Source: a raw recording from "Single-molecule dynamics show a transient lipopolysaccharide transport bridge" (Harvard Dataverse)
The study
The authors fluorescently label one subunit at a time (LptA, B, C, D or E) of the machine that carries LPS from the inner to the outer membrane, and image single molecules in bacteria (inferred to be live Escherichia coli) by TIRF, which lights only the cell side next to the coverslip.

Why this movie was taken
It is one of many recordings collected to measure spot lifetimes, with dark gaps between exposures; other sets track motion or alter LptC or LPS synthesis. Here cells are untreated and no stimulus is recorded. Yellow to white is LptC, the inner-membrane-anchored subunit (tag and dye unknown). Blue is cell bodies from one inverted phase-contrast still taken about 53 s earlier and repeated in every frame, so it cannot show change and may be offset. Single panel, 30.7 µm square, 0.080 µm per pixel; 150 frames, 0.82 s apart (500 ms exposure), 0 to 121.8 s, the start of a 239 s recording. The crop is spot-rich, smoothed and background-subtracted, with fixed contrast (brightest objects saturate) and no bleach or drift correction. Spots may vanish by bleaching, blinking or leaving the lit zone; some may be dye on the glass.

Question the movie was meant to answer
Where do LptC spots appear, do they stay in place or move, and how long does each remain visible?

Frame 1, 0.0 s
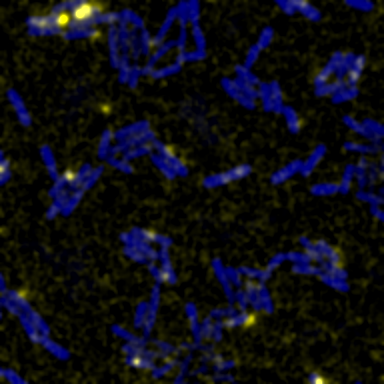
These rod-shaped bacteria, inferred to be *E. coli*, must keep supplying LPS to the outer leaflet of their outer membrane. From other work, the ABC transporter LptB2FG uses ATP to extract LPS from the inner membrane and pass it to LptC, whose single helix anchors it there while its periplasmic domain hands LPS to LptA. LptA links to LptD/E in the outer membrane, completing a bridge. An LptC molecule in a bridge should be held nearly still by the slow-moving outer membrane, while unbridged LptC should diffuse in the inner membrane. How long a spot persists in place may therefore report bridge lifetime, capped by bleaching and blinking.

At the start, untreated cells lie singly and in small groups, and resolved LptC signal is sparse and uneven: many cells show none, while a few carry compact spots along their sides or near their ends. One group holds two saturating objects, probably several molecules or aggregated dye rather than single LptC. A lone rod shows diffuse signal along its body, possibly LptC blurred by diffusion during the 500 ms exposure, or autofluorescence. A spot far from any cell is probably dye on the glass, and spots at cell edges are ambiguous because the cell outlines may be offset. One frame cannot separate held from moving LptC.

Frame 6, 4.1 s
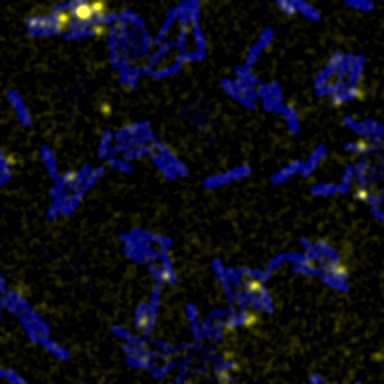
LptC appears to be in two mobility states, one held and one roaming. A spot in the small chain below the middle of the field stays in place in every exposure over 4 s, as does the bright spot at the end of a lower rod, as expected for LptC held in a bridge, although clumped or glass-bound dye would also stay put. The off-cell spot persists too, so persistence alone does not prove bridging.

In the lone rod, the signal spreads along the body, gathers toward one end by 1.6–2.5 s, spreads again and is gone by 4.1 s. This makes steady autofluorescence, suggested earlier, unlikely and favours LptC diffusing in the inner membrane. Elsewhere, in the central group, haze gives way to a compact spot at 4.1 s, and spots at the right margin appear by 3.3 s and remain. These could be LptC being captured by a bridge, but a pause, recovery from blinking or entry into the lit zone could look the same. Another spot in a lower group fades by 2.5 s, through release, bleaching or blinking.

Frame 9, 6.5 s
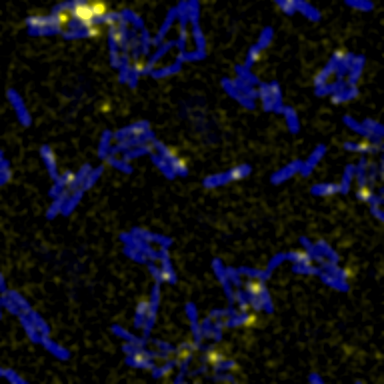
LptC mostly roams in these cells, while a minority stays put. In the central lone rod, dark at 4.1 s, a spot sits at one end at 4.9 s, then about 2 µm away, past mid-cell, at 5.7 s, where it remains at 6.5 s. One molecule may have crossed the cell and paused, but such a leap is large for a membrane protein, so two molecules lighting in turn is equally possible.

In the lower group, the bright spot shifts nearly 1 µm along its cell at 5.7 s and is back within about 0.2 µm of its old place by 6.5 s, through a brief excursion or a second molecule lighting while the first was dark. Its neighbour at the rod end barely moves. The small-chain spot also holds, consistent with LptC tethered in a bridge, though the off-cell spot persists too.

The right-margin spots do not simply remain, as noted earlier: both weaken at 4.9–5.7 s, and both relight within about 0.3 µm by 6.5 s. Return to a favoured site, blinking or replacement could explain this, so a gap need not mean bridge release.

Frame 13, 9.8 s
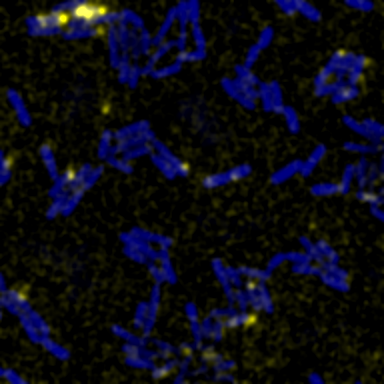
One long-held LptC has now gone dark. The small-chain spot, in place since the first frame, is present at 8.2 s and absent at 9.0 and 9.8 s, so it was visible for at least 8 s before an abrupt end. A bridge letting go of LptC could do this, but so could bleaching or blinking of a single dye. In the lower group, the bright spot dims by 9.0 s with little displacement, more like loss of some labelled molecules or defocus than escape along the membrane. Its rod-end neighbour and the off-cell spot persist.

The central lone rod is dark at 7.4 s, shows LptC at one end at 8.2 s, and has two separate spots at 9.8 s. This favours at least two LptC molecules over the earlier single crossing, though movement within one exposure remains possible. Near the bottom margin, a rod's LptC appears at 7.4 s and fades by 9.8 s, probably a brief pause or a blink.

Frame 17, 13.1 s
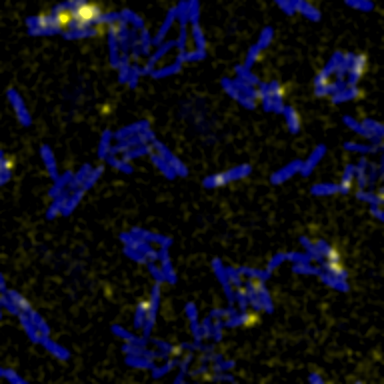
LptC keeps alternating between roaming and holding still. In the group of cells at the lower right, LptC lights the edge of one cell at 10.6 and 11.4 s, falls to haze at 12.3 s, then gives two spots about 1 µm apart by 13.1 s, at least 1 µm from the first site. Two spots at once require at least two LptC molecules, probably diffusing and briefly slowing in the inner membrane. In the central lone rod, LptC again shifts between ends, fading at 12.3 s before reappearing.

At the right margin, LptC near a rod's end stays close to one site from 11.4 to 13.1 s, a possible new bridge. The persistent lower-group rod-end spot and the off-cell spot also remain.

Another early stay has ended: in the V-shaped group at the left, LptC held one site in every exposure from the start to 9.8 s and is dark from 10.6 s, through release, bleaching or a long blink. The small-chain site also stays dark. LptC lights instead in a neighbouring rod of that chain from 12.3 s, nearly 3 µm away, so this is another molecule and not a recovery from blinking.

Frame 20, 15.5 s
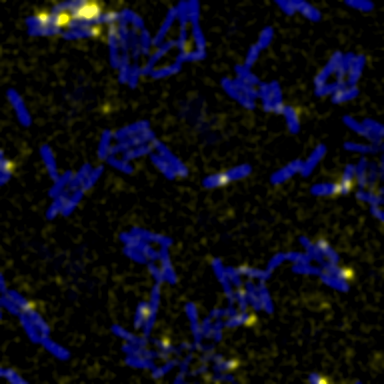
Two LptC signals in the lower-right group part progressively, which is good evidence for separate molecules diffusing in the inner membrane rather than blinking in place. They are about 1 µm apart at 13.1 s and about 3 µm apart at 15.5 s, each having moved roughly 1 µm. The one nearer the cell end smears at 14.7 s, then becomes compact and brighter at 15.5 s, as expected if LptC slowed, perhaps on capture by a bridge, though a pause at the cell end would look the same.

In the small chain, the newly lit rod's LptC slips about 0.5 µm along its cell by 15.5 s while the off-cell spot holds its position, so it is not tightly tethered; the chain's original site remains dark. Near the right margin, LptC has held for about 4 s, strengthening that bridge candidate, and a second spot flickers in the adjoining rod end. In the lone rod, LptC vanishes at 14.7 s and reappears near its 13.1 s site, through blinking or return.

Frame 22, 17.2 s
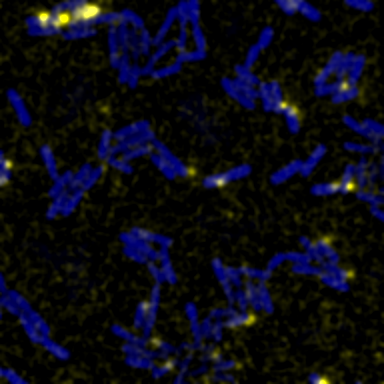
LptC's stay at the cell end in the lower-right group was brief or interrupted, which weakens my suggestion that a bridge had captured it. The compact spot is gone at 16.3 s and returns only faintly near the same site at 17.2 s, so blinking, or departure followed by return, is as likely as stable tethering. Its former neighbour stays within about 0.5 µm of its 15.5 s site, as if it too has slowed after parting.

LptC in the central lone rod repeats this gap, falling to haze at 16.3 s and relighting about 0.3 µm from its earlier place.

Elsewhere, two LptC spots sharpen from haze where neighbouring cells meet in the upper-right chain and stay about 1 µm apart through 17.2 s. They are probably separate molecules slowing or pausing. Near the right margin, the bridge candidate brightens and holds its site while the flickering spot in the adjoining rod end fades and partly recovers, so neighbouring signals vary independently, arguing against a shared focus change.

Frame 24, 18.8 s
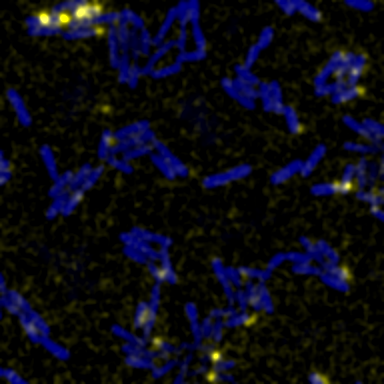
Most of the LptC stays in this interval are short, as expected if much of the pool diffuses in the inner membrane and only pauses. In the upper-right chain, both neighbouring spots are gone by 18.0 s, so their joint hold was not lasting. At 18.8 s LptC appears faintly at the free end of the last cell, over 1 µm away, either one of the pair after moving or a different molecule. The central lone rod also goes dark.

In the crowded lower group, LptC does the opposite: a weak spot brightens over three exposures at nearly one site, and a second appears about 1.7 µm away. The first may be slowing into a bridge, but a second molecule arriving or deeper entry into the lit zone would also brighten it.

Near the right margin, the bridge candidate holds with only a slight shift, now for about 7 s, while the spot in the adjoining rod end disappears and returns. The off-cell spot also persists, so stillness alone remains inconclusive.

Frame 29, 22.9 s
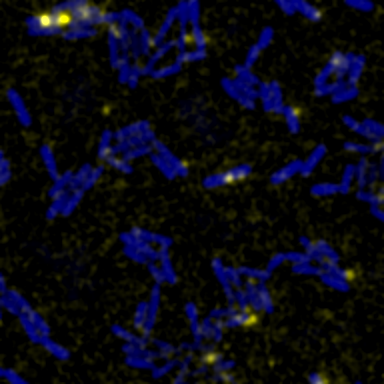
Several long LptC stays end here, independently of one another, as expected if each molecule is released or bleaches at its own time. In the lower group, the spot that had been brightening holds through 20.4 s, is gone at 21.3 s, then returns dimmer about 0.5 µm away at 22.9 s. Near the right margin, the bridge candidate, held for about 8 s, disappears at 19.6 s. LptC then comes and goes in the adjoining rod end, shifting along the rod.

At the far cell end of the lower-right group, LptC blinks out for one exposure at 22.1 s and returns within about 0.2 µm. Yet its position wanders by about 0.5 µm from exposure to exposure, so a molecule confined near the pole fits better than a tight bridge. Elsewhere, the lower-group rod-end LptC stays in every exposure while a second signal comes and goes beside it. The lone rod relights near mid-cell at 20.4 s, and by 21.3 s its far end is lit as well, then mid-cell again at 22.9 s. Both sites at once suggest at least two LptC molecules, though movement within one exposure remains possible.

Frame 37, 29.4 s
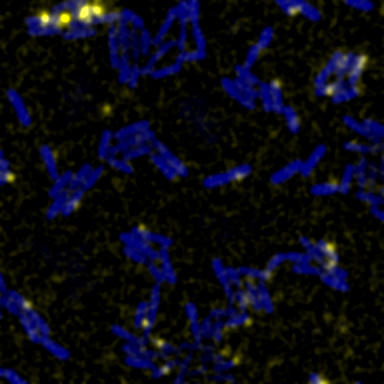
LptC's longest-watched stay ends abruptly while roaming continues. The lower-group rod-end spot, lit in every exposure since the first frame, keeps a steady brightness through 27.0 s, then loses most of it in one exposure, leaving a weak signal about 0.3 µm away. A single step after 27 s is what one held molecule leaving or one dye bleaching would give, and argues against gradual thinning of a cluster. The remainder is probably a second molecule the brighter one had masked.

At the far cell end of the lower-right group, LptC is lit in most exposures through 26.2 s and absent from 27.0 s. It wandered over about 0.6 µm, as expected for confinement at a pole. A second LptC, about 2 µm away, is compact from 24.5 to 26.2 s but only haze at 27.0 s, then signal spreads along the neighbouring cell edge, as expected for a short pause followed by diffusion.

Where the two groups meet, LptC brightens over 27.0–28.6 s and is nearly gone by 29.4 s, too brief to support bridging.

In the group with two saturating objects, haze condenses from 25.3 s into two further bright, shifting spots, probably several LptC molecules gathering, though cell movement toward the glass could also brighten them.

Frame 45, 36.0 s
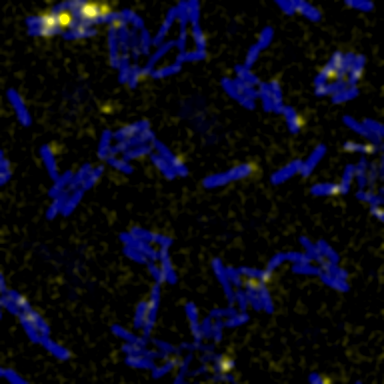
LptC both pauses and stays put in neighbouring cells here, which fits a mixed pool of diffusing and held molecules. In the cells left of the junction between the two lower-right groups, haze and weak spots give way to a compact LptC spot that stays at one site from 33.5 to 35.2 s. By 36.0 s that site is empty and a dimmer spot lies about 0.8 µm away, through release and movement, or replacement by a second molecule. At the junction itself, LptC holds within about 0.2 µm in every exposure from 32.7 to 36.0 s, where faint signal was seen at 29.4 s, so my "too brief to support bridging" now looks premature; repeated visits or blinking remain possible.

The weak remainder at the lower-group rod end is dark from 30.2 s, so LptC's occupation of that site since the first frame is over. In the right-hand group, LptC along the cell edge is gone by 31.9 s. The lone rod's LptC appears progressively nearer one end from 31.9 to 36.0 s, with a dark gap, probably by diffusion.

Among the saturating objects, one stays fixed while its neighbours shift, arguing against whole-cell movement alone.

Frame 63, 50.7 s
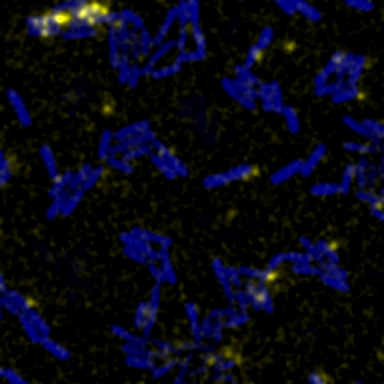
LptC is still dividing its time between short halts and movement, but two unbroken stays begin. At the junction of the two lower-right groups, LptC is dark from 37.6 to 42.5 s, then holds within about 0.1 µm in every exposure from 43.3 to 50.7 s. It is a stronger bridge candidate than the earlier halt, about 0.4 µm away, and probably a new site. In the upper-right ring of cells, LptC appears at 44.1 s and likewise holds one site to 50.7 s.

In the lower group, a bright LptC spot holds from 36.0 to 40.9 s, then drops in one exposure to a weak trace; by 43.3 s its site is empty and other spots lie 1–1.6 µm away. So sudden an end fits release or bleaching of one molecule, with different LptC lighting nearby.

The lone rod's LptC is on the opposite half at 45.0–45.8 s and back at the first end by 50.7 s. Both ends are lit at 46.6–47.4 s, so at least two molecules take part.

A new spot off any cell appears at 37.6 s, is dark from 40.1 to 42.5 s and relights in place. If it is dye on the glass, blinking alone can mimic release and rebinding.

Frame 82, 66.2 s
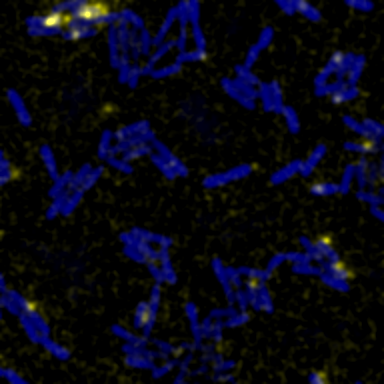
LptC at the junction of the two lower-right groups ends its stay after a second signal lights beside it. At 51.5 s the spot brightens sharply and shifts about 0.4 µm in one exposure, holds there to 56.4 s, then drops in one step to a faint signal near the first site, gone by 60.5 s. Two molecules explain this best: a bright one visible for about 6 s, and a dimmer one that may have stayed from 43.3 to 59.7 s, about 16 s. The dimmer one remains a bridge candidate, though bleaching would end it just as release would.

In the upper-right ring, LptC keeps its site in every exposure, now for 22 s. In the cells left of the junction, LptC is compact at 58.9 s, over 1 µm away at 59.7 s and partly back at 60.5 s, so it roams back and forth or belongs to two molecules. In the right-hand group, LptC occupies one edge at 58.9 s and another nearly 2 µm away at 61.3 s; by 62.1 s both are lit, requiring at least two molecules.

The long-lived off-cell spot dims to about half at 61.3–62.1 s but never goes dark. The newer one, relit at 43.3 s, vanishes after 54.8 s, so dye off the cells can imitate a 12 s stay.

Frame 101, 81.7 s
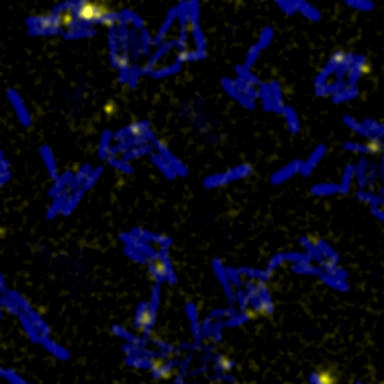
LptC in the two lower-right groups made mostly short stays, while in the upper-right ring it kept one site in every exposure, now for over 37 s. This is the longest hold on a cell so far, so it is a bridge candidate unless it is dye on the glass beneath. In the right-hand group, one spot held within about 0.2 µm from 68.7 to 71.1 s and was gone by 73.6 s, while its neighbour faded by 71.1 s. Such separate endings suggest individual release, bleaching or blinking. At the junction of the groups, LptC was faint at 76.8 s, then bright and steady at one site from 77.7 to 80.9 s and gone by 81.7 s. Its abrupt ending fits one molecule switching off or leaving; about 4 s is too brief to favour a lasting bridge, but the repeated lighting hints at a revisited site.

Among the saturating objects, the outermost collapsed to haze between 71.1 and 76.8 s while its neighbours stayed bright, so a cluster probably dispersed or bleached locally.

The long-lived off-cell spot brightened markedly by 79.3 s, and another was lit only from 69.5 to 71.9 s. Brightening therefore need not mean more LptC joining a site.

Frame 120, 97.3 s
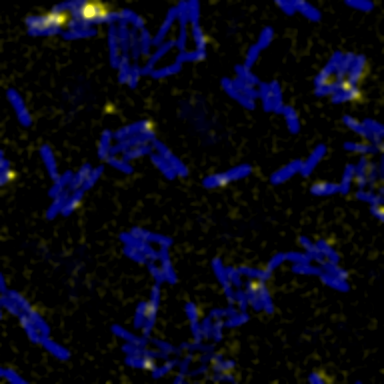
LptC's longest hold on a cell ends, while most other halts stay short. In the upper-right ring, the site lit in every exposure since 44.1 s weakens from 84.2 s and is lost after 86.6 s, a stay of about 42 s. Bridge release, bleaching or drift out of the lit zone could end it, and a fade over several exposures is less like one dye switching off.

In the left of the two lower-right groups, dim signal at 92.4–94.0 s is followed by a brighter LptC spot that stays within about 0.1 µm from 94.8 to 97.3 s, a new bridge candidate but a young one. In its neighbour group, a bright LptC spot holds from 89.1 to 91.6 s and is gone by 92.4 s.

A rod near the right margin carries compact LptC at one end at 86.6 s, haze about 1 µm away at 89.9 s, nothing at 92.4 s, then a spot at the haze's site at 94.8 s, probably diffusion followed by a pause, or a second molecule. In the upper-right chain, LptC spreads over more than 1 µm at 84.2 s, from one mobile molecule or two.

The outermost saturating signal rebuilds into a bright row by 97.3 s, so my "dispersed or bleached" reading at 81.7 s now needs fresh LptC arriving, or favours blinking or focus. The off-cell spot dims but persists.

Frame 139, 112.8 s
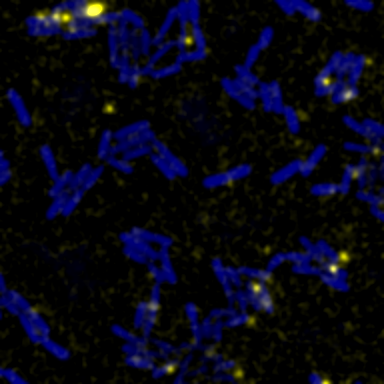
LptC makes several stays of 7 s or more here. In the left of the two lower-right groups, the bridge candidate lit since 94.8 s keeps its site in every exposure through 105.5 s, about 11 s. It is dark from 106.3 to 109.5 s, then LptC lights brighter and about 0.2 µm away from 110.4 s and holds that new position. The five-exposure gap, small offset and greater brightness suggest a different molecule more than one tethered dye blinking. A separate LptC about 1 µm away was already lit before the loss, so it need not be the escaping molecule.

Among the thin cells right of the saturating objects, LptC holds from 98.9 to 106.3 s, goes dark, then relights at 107.9 s and holds about 0.2 µm away from 108.7 s, so it is another candidate, unless it is dye on glass.

At the free end of the upper-right chain, LptC lights intermittently from 103.8 s, then holds one site from 109.5 to 112.0 s, about 0.5 µm from its 104.6 and 107.9 s site, as short halts rather than a steady drift. In the right-hand lower group, a spot holds briefly, vanishes by 110.4 s, and two light up by 112.8 s, requiring at least two molecules. The off-cell spot persists, so stillness alone cannot prove bridging.

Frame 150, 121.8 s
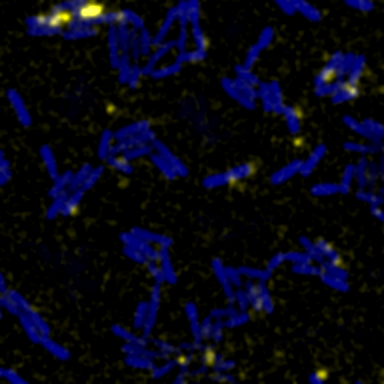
LptC ends two recent stays while mobile molecules keep coming and going. In the left of the two lower-right groups, the LptC relit at 110.4 s holds its site through 116.9 s, about 7 s. At 117.7 s only a dim trace is left there, with brighter signal about 1.5 µm away, and by 118.5 s the site is dark. Among the thin cells beside the saturating objects, the other candidate holds through 115.3 s, relights briefly at 116.9–117.7 s and is gone by 119.3 s. Bridge disassembly or bleaching could explain both.

In the upper-right ring of cells, three spots at 117.7 s require at least three LptC molecules. One stays within about 0.2 µm until 120.2 s; by 121.8 s that site is empty and another, over 1 µm away, is lit, through movement or replacement. The lone rod finishes with LptC at mid-cell and one end, again at least two molecules.

The off-cell spot has lasted the whole movie, so neither lasting nor holding still identifies a bridge by itself.

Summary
From other work, LptB2FG extracts LPS from the inner membrane using ATP and passes it through LptC and LptA to LptD/E in the outer membrane (PMC9972910). LptC in a complete bridge should be nearly immobile, while free LptC should diffuse; another inner-membrane protein, TolA, loses its free diffusion when linked to outer-membrane proteins (PMC5852019). In these untreated cells LptC did both throughout, with no clear change in behaviour. In the lone rod it spread, gathered and reappeared at either end or mid-cell. Two lower-right signals parted from about 1 to 3 µm between 13.1 and 15.5 s, probably two diffusing molecules. Most halts were short, but some LptC held one site in every exposure: about 8 s in the small chain, 10 s in the V-shaped group, 27 s at the lower-group rod end (0–27 s, ending in one step) and about 42 s in the upper-right ring (44–87 s). Others held about 8 s at the junction of the lower-right groups, before a second signal lit beside it, and about 11 and 7 s at two sites 0.2 µm apart in the left of those groups (95–106 s, 110–117 s). Mixed mobility fits LptC joining and leaving bridges, but bridge assembly itself was not seen. Overall signal roughly halved, mostly in the first minute, and fewer spots were visible, probably through bleaching, but it did not exhaust the visible pool.

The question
Partly answered. LptC spots appear along cell sides, at ends and where cells meet, in some cells more than others. They both move (13.1–15.5 s) and stay (0–27 s; 44–87 s). Visible stays range from a single exposure to about 42 s, most lasting only an exposure or two. These are visible times, not bridge lifetimes: bleaching, blinking and replacement are unresolved, and a relit site is often offset by 0.2–0.4 µm, as if by another molecule. The off-cell spot, present from 0 to 121.8 s, and two others lasting about 3 and 12 s show that such stays can occur without a bridge. The long-lived one also shifts about 0.4 µm overall, probably drift, which blurs long comparisons of position.

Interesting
Cells differ in LptC signal. The lone rod shows compact spots in nearly half of the exposures, while the nearby pair of rods shows none in any. This could reflect expression, labelling or contact with the glass. Sure of the pattern, unsure of the cause. Test with total LptC measurement per cell and a uniform membrane marker.

Some regions seem revisited: the lower-right junction is lit at 28–29, 33–37, 43–60 and 77–81 s, at positions spread over about 0.7 µm, and the lower-group rod end relights several times after 80 s. This could mean favoured bridge sites, trapping where cells curve or meet, blinking or dye on the glass. Low confidence. Test with drift-corrected two-colour imaging of LptC and LptD, plus unlabelled cells.

The group with saturating objects redistributes its signal: one bright site dims by 22.9 s while another brightens, and the first is bright again by 66.2 s. LptC may cluster and exchange there, perhaps in overexpressing or damaged cells; focus changes or blinking also fit. Sure of the change, unsure of the cause. Test with a viability dye, photobleaching-step counts and a transport-defective LptC.

